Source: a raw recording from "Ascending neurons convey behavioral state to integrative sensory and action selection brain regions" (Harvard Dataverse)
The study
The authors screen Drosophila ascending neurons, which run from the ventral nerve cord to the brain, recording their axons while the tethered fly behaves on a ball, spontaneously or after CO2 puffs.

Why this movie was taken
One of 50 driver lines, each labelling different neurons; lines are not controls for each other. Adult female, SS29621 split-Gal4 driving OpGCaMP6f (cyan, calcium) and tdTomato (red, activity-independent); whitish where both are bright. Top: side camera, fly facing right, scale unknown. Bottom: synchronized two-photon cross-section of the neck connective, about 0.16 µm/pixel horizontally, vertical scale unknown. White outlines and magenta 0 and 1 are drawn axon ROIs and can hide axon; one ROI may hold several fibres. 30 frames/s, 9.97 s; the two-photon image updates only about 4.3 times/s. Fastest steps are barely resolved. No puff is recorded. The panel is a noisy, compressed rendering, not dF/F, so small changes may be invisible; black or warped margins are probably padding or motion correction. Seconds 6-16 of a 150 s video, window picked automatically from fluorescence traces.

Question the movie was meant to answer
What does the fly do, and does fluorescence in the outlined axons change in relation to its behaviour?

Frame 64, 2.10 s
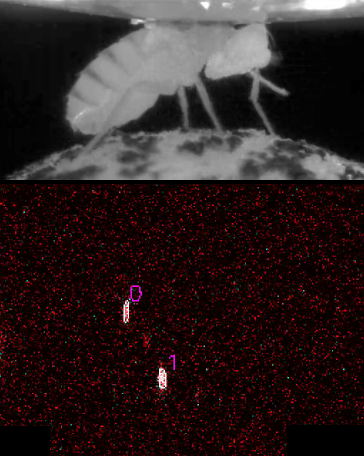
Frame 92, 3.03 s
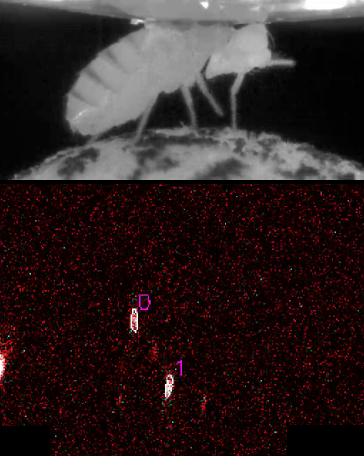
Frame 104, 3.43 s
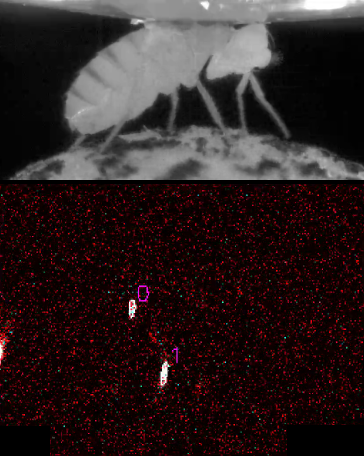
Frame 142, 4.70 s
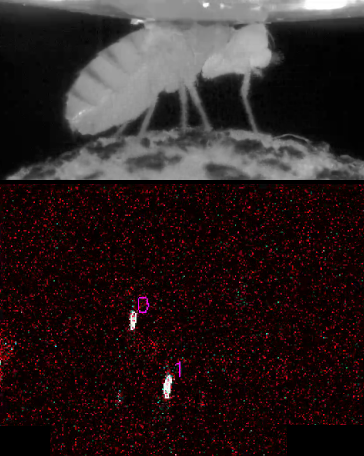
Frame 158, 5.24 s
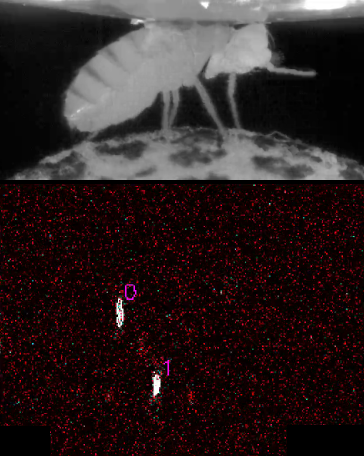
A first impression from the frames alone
The shared calcium rise appears by about 3.27 s, before the first visible reversal of this phase and well before the fastest runs. Seen: OpGCaMP6f against tdTomato is already up in both ROIs in the sample at about 3.27 s, when the fly is in a moderate forward run. The ball reverses from about 3.3 s, and the first fast run starts near 4.07 s. Established: OpGCaMP6f lags spikes, so firing would have risen earlier still. Inference: the axons may carry a drive or arousal-like signal that leads vigorous movement, and not only sensory feedback from fast legs. This sits uneasily with the summary's link to ball speed in the preceding half second. It is one transition sampled every 0.23 s.

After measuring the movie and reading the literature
Calcium rise comes with fast turns, not before
In one bout, two fly neck axons brightened at about 3.3 seconds, but the fly had already begun fast left-right turning about 0.2 seconds earlier, so this movie does not show the axons leading vigorous movement.

The tests that would settle order could not be run: there is one onset in one 10 s excerpt, sampled every 0.23 s, without raw dF/F or scan times. One fit also went against my reading and is given below.

The claim was that calcium in two SS29621 ascending axons rises by 3.27 s, before vigorous movement, hinting at a drive that leads it. A rise is seen. ROI 0 goes from 0.84 to 0.96 green/red (+2.9 SD) and the bout stays bright until about 6 s. ROI 1 is only +1.6 SD at 3.27 s and clear from 3.50-3.73 s. The green halo around the outlines does not rise at 3.27 s, though it is higher over the bout.

The first reader judged vigour by forward running and missed turning. Tracking the ball in three axes shows a fast turn starting near 3.05 s, peaking at -3.3 rad/s at 3.15 s and swinging to +3.6 at 3.38 s, the 'reversal'. Total speed beats all earlier values at 3.13 s; strip shear confirms the turn. The two-photon image jumps when both forelegs leave the ball, so samples were probably acquired during their display. In this 1 of 1 onset, movement comes first or coincides.

Smoothed total speed (0.7-1 s, zero delay) matches calcium at r = 0.91-0.93; 0 of 48 matched shifts reach it (maximum 0.87). Yaw of either sign explains more than forward speed. All 7 turns above 3 rad/s are followed by raised calcium, but all lie in one bout; 0 of 9 scorable slower turns are. Within periods the correlation is weak and it vanishes at 7.4-10 s, so bout state and graded speed cannot be separated.

Against me, fitting filter and delay together favours calcium 0.23 s ahead (70% of bootstraps, r 0.942 v 0.929). The same fit favours negative delays in SS29579 and SS42740, where 0 of 2 onsets show a clear lead, so I give it little weight, but a lead of one sample or less stays open.

Compression, saturation, drawn outlines and the 4.3 Hz display could shift the apparent onset by a sample or fake the size of one sample; they are unlikely to make a 12-sample rise in both axons. The window was picked from fluorescence traces, which favours showing an event. Cause is untested: feedback and command copy look alike here. The source paper (PMC10076225) already describes walking signals in ascending axons, and PMC6197219 says calcium this slow cannot order signal and movement. What is left as new is a one-bout hint of non-directional turning preference.

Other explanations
(1) Drive or arousal-like signal starting up to about 0.2 s before the turns: about 0.15. For: the joint fit prefers -0.23 s, and indicator lag. Against: fast rotation precedes the first clear sample, a zero-delay filter predicts that sample, and the same fit gives negative delays in two movies without a clear lead.
(2) A behavioural state (one energetic turning bout, 3.1-6 s) rather than graded speed: compatible with the 7 of 7 and 0 of 9 turn counts and weak within-period correlation. Not separable from vigour with one bout; included in the best explanation.
(3) Efference copy simultaneous with movement: not separable from feedback; included in the best explanation.
(4) Focus, motion, outline or display-saturation artefact: about 0.1. For: ROIs deform, red saturates, drawn outlines enter the ROI, and the halo failed to rise at 3.27 s. Against: about 12 raised samples in both ROIs by three measures, halo also higher over the bout, and a fall while the ball is nearly still.
(5) Noise: about 0.05 for the exact 3.27 s onset; the ROI 1 sample at 3.27 s alone could well be noise.

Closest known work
Nearest: PMC10076225 (source; opened): same preparation, AN walking signals fitted by kernel-convolved behaviour; no lead claimed for this line in the passages read. Left as new: only a one-bout hint that this pair weights turning of either direction over forward speed.
PMC6197219 (opened): neck-connective imaging of MANs and MDNs; states that ~1 s decay prevents saying whether signals precede behaviour; other cell types.
PMC10495430 (opened): brain cells fitted by exponentially filtered running with fitted time constant and shift, most following with a small lag; it warns that shifts comparable to tau are not true lags. Brain, not neck axons.
PMC10168698 (opened): most walk activity starts at or after onset, a few posterior-slope components before spontaneous walk; ANs proposed as the bottom-up route. Whole brain, rest-to-walk.
PMC9605690 (abstract only): descending neuron populations.

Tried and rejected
Green halo outside the outlines: too noisy to time the onset and did not rise at 3.27 s. Ball-geometry fits failed in SS29579 and SS30303 (legs in the edge mask) and a fixed radius was used there and in SS42740 and SS45605; usable for onset, not calibrated yaw. Signed yaw against ROI difference: nothing. Forward speed alone: weaker. Speed does not predict calcium at 7.4-10 s.

